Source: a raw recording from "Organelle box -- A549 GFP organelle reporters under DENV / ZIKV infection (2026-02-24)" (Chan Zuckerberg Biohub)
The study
Live A549 human lung adenocarcinoma cells, each well carrying one GFP-tagged organelle marker, were imaged in 3D every 6 h on a spinning-disk confocal, uninfected (two wells) or infected with dengue or Zika virus.

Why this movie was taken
It is one field of Zika-infected well D5 in a systematic collection, not chosen for what it shows. With this marker there are 9 Zika, 9 dengue and 17 uninfected fields; fields of one well may overlap and are not independent replicates. Left panel: GFP-RAB11A (recycling endosome marker), maximum projection that may not span the whole cell depth, gamma 0.7, fixed contrast, brightest parts may saturate. Right panel: label-free phase of the same field, one plane. 0.352 µm per pixel. Only 4 frames, at 0, 6, 12 and 18 h after the first frame; filming began a few hours after virus addition, and the dose is not given. No channel shows which cells are infected. Cells can move, divide or detach unseen between frames. Bleaching, drift and focus are uncorrected.

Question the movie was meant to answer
Does the distribution or brightness of the RAB11A reporter, or the cells' appearance in phase, change over 18 h in a Zika-infected well, or not?

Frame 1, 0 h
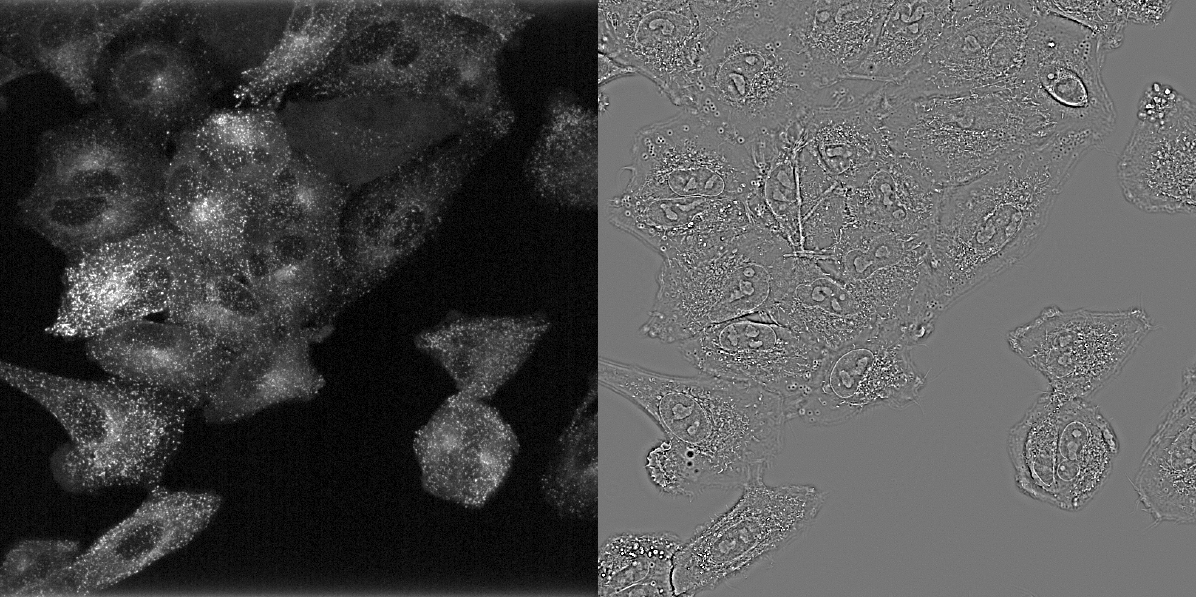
These A549 epithelial cells sort internalised membrane through endosomes, and RAB11A is the GTPase that marks the slow recycling branch. In its active form it recruits effectors that link carriers to dynein, kinesins and myosin V, so cargo such as transferrin receptor and integrins cycles between a compartment near the centrosome and the plasma membrane. Zika virus enters by endocytosis and, in other work, replicates on remodelled ER and leaves through the secretory route. The experiment asks whether infection disturbs the recycling compartment, directly or through general cell stress.

At this point the compartment looks typically organised. Most cells carry many separate RAB11A puncta through the cytoplasm, several concentrate them beside the nucleus, probably around the centrosome, and nuclei are largely excluded. One strongly labelled cell at the island's left edge also packs puncta into a pointed protrusion, perhaps delivering membrane there. Other cells show mostly diffuse signal, which may include cytosolic reporter; the brightness differences probably reflect unequal expression as much as physiology.

In phase, most cells are spread and attached, with clear nuclei and nucleoli, though a few contain conspicuous vesicles. Virus was added hours ago, so this is an early reference, not an uninfected baseline, and no infected cell can be identified.

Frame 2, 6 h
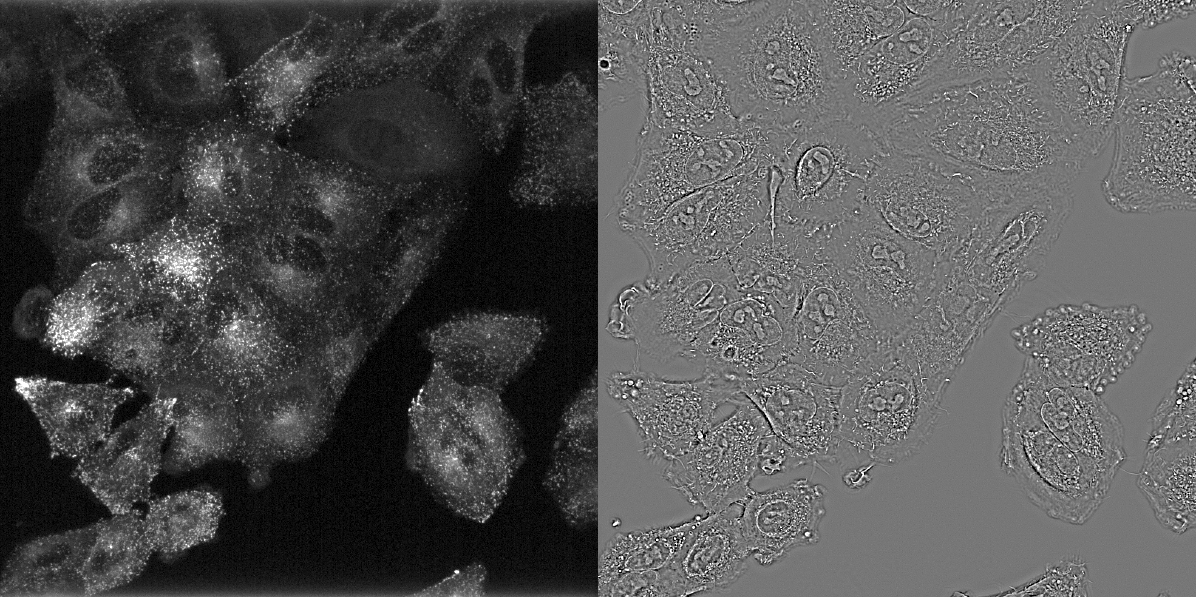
The recycling system stays intact over these 6 h while the cells rearrange around it. Most cells still carry separate RAB11A puncta, and several keep a juxtanuclear cluster, so sorting and centrosome-directed transport probably continue. There is no shared collapse, dispersal or brightening of the compartment.

The clearest differences in RAB11A lie at the island's edge. Two strongly labelled neighbours now occupy the region of the single brightest cell: one gathers its puncta centrally, the other packs them toward its free edge. They could be daughters that inherited the reporter, or cells that moved; the gap hides which. Beside them, two angular cells now lie where one elongated cell was, with RAB11A concentrated at some corners, possibly supplying membrane and integrins to protrusions.

In phase, most cells remain spread with distinct nucleoli, but the uppermost cell of the small detached group has become beaded along nearly all its free margin, with about twice as many bead-like profiles there as at 0 h. RAB11A does not fill these beads, so they are probably blebs or other vesicles rather than swollen recycling endosomes. Uninfected A549 cells in the same collection show equally heavy beading by this time, so it gives no evidence of a Zika effect.

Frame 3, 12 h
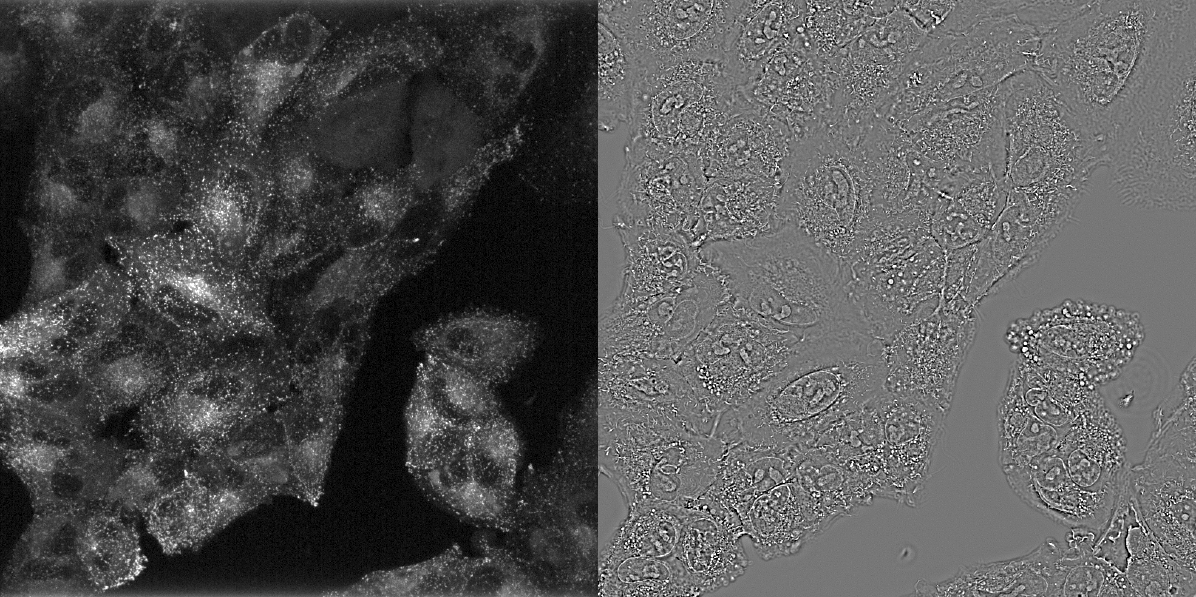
The island is closing up and probably growing while its recycling compartment stays organised. The gaps around the angular cells have filled into a nearly continuous sheet, and cells now cover about 86% of the field against 80% at 6 h, as spreading, migrating and dividing epithelial cells would do. The large cell with smooth, nearly puncta-free signal is now replaced by two adjoining cells with the same unusual pattern, best explained by a division whose daughters inherited it. The detached group also shows more nuclei.

RAB11A follows these shape changes. A strongly labelled cell, probably one of the earlier bright pair, is now broad and flat, with its puncta spread outward around a compact cluster beside the nucleus. Peripheral accumulations persist mainly at remaining free corners, which fits delivery to active edges.

The uppermost cell of the detached group keeps its rim of beads, now more conspicuous in phase and only slightly more numerous, still without matching RAB11A-filled structures. It stays attached with a clear nucleus, which suggests sustained blebbing or vesicle accumulation rather than collapse. Because uninfected cells also carry such beads for hours, this is probably local stress or ordinary cell-to-cell variation. Its neighbours remain spread, and no field-wide Zika effect is evident.

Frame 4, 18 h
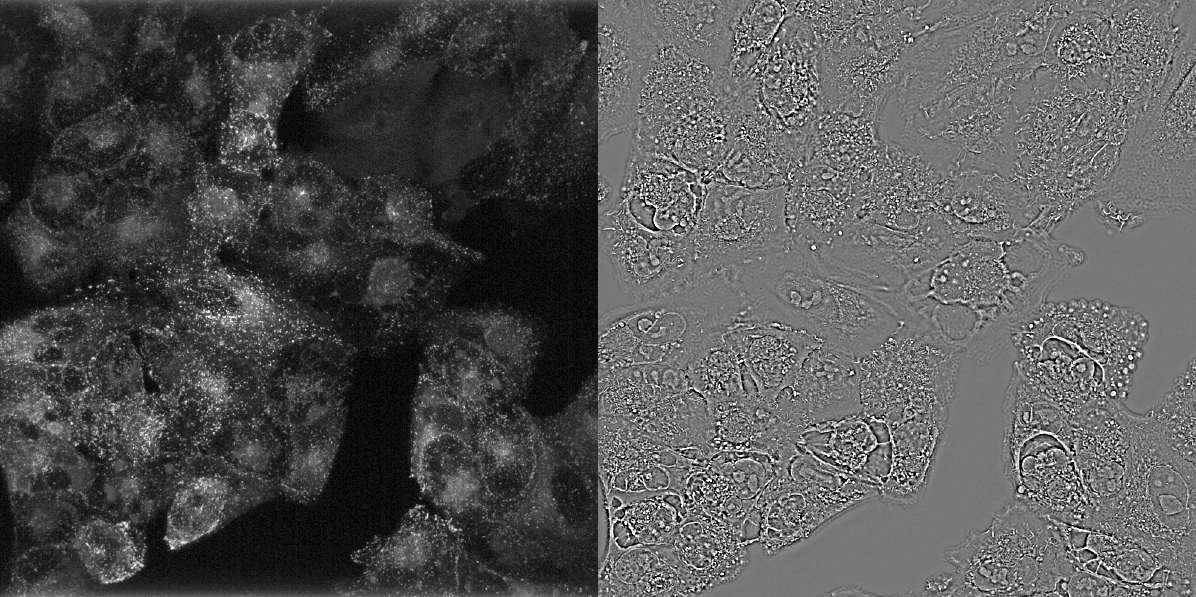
Cells across the field now change shape, while their recycling compartments stay punctate. In the main island and the detached group, granular cell bodies have rounded up inside thick, curved boundaries, beside clear chambers. At the island's margin, one cell has drawn up between clear blister-like spaces and thin extensions. Several chambers hold far less reporter than the adjoining bodies, so they are probably vacuoles, fluid trapped between cells or very thin cytoplasm rather than cytosol-filled blebs.

Three uninfected fields from two wells lack comparable clusters of chambers at this time, even one whose cells cover the whole field, so crowding alone is an unlikely cause. Two other fields of this Zika well show them. In other work, Zika-infected A549 cells begin rounding enough to lower impedance about 24 h after infection [PMC9431523], and Zika induces ER-derived vacuoles in other cells [PMC6971992]. Early cytopathology is therefore plausible, but a well-specific effect remains possible and no cell is identified as infected.

RAB11A puncta line some of these contours and contacts, probably because carriers are displaced to, or delivered at, cell borders. The broad bright cell keeps its juxtanuclear cluster, so its recycling hub persists. The smooth-signal pair is dimmer, perhaps through thinning, focus or bleaching.

The detached group has spread into its neighbours. Its beaded cell still carries much of its rim of beads, and a rounded, puncta-rich body, probably a neighbour, now indents or overlaps it.

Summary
RAB11A recruits motor-linked effectors to recycling endosomes, returning internalised receptors and integrins from a hub near the centrosome to the plasma membrane. At 0 h, most of these A549 cells carried scattered RAB11A puncta, several had a juxtanuclear cluster, and reporter level varied widely. By 6 h, the cells had rearranged, RAB11A accumulated at some free edges and corners, where recycling may have supported protrusion, and one detached cell had become beaded along its free margin. By 12 h, gaps in the island had filled and one smooth-signal cell had been replaced by an adjoining pair, probably through an unseen division. By 18 h, the beading persisted, and across the field granular cell bodies had rounded up inside thick, curved contours beside clear chambers. Puncta persisted and lined some contours. The cells therefore kept a recognisable recycling compartment while spreading, probably dividing, and later changing shape. Still images cannot show whether cargo recycled normally.

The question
For RAB11A, no shared change; for phase appearance, yes, late. Individual cells redistribute RAB11A between juxtanuclear clusters and edges, but typical reporter brightness within cells and the density of puncta stay within about 10% over 18 h. The brightest signals fall by about 17%, but they also fall by 7–22% in three uninfected fields, so this is not a sign of infection. In phase, curved contours and chambers become widespread between 12 and 18 h, and contrast within cells rises by about a quarter. Two other fields of this Zika well change the same way, whereas three uninfected fields from two wells show no such rise and no comparable chambers, even at full confluence. Beading, by contrast, is just as heavy in uninfected cells. The late shape change is therefore associated with this Zika well and fits early cytopathology: in other work, Zika-infected A549 cells start rounding and losing impedance about 24 h after infection [PMC9431523]. It cannot be attributed firmly, because there is only one Zika well, its fields may overlap, and infected cells are unidentified.

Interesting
1. The smooth-signal cell and its probable daughters almost lack puncta. Their reporter may be cytosolic, perhaps inactive or poorly prenylated, or their recycling endosomes may differ. The pattern is clear; its cause and inheritance are uncertain. Frequent imaging, endogenous RAB11A staining and transferrin recycling would test this.

2. The detached cell's beads appear by 6 h, peak modestly at 12 h and largely remain at 18 h, without matching RAB11A-filled structures. Since uninfected cells bead as heavily, this is probably sustained blebbing or vesicle storage unrelated to Zika. I am moderately confident, if it is the same cell. Imaging every few minutes with membrane, lipid and lysosome dyes would test it.

3. At 18 h, rounded bodies sit beside clear chambers that hold little reporter, with RAB11A lining some borders. Cells may contract away from neighbours, form vacuoles, overlap or, more speculatively, enter one another. Crowding alone is unlikely, because a confluent uninfected field lacks comparable chambers; confidence in any one cause is low. Confocal stacks with membrane, ER and junction markers plus viral envelope staining, in several infected and uninfected wells, would distinguish these.

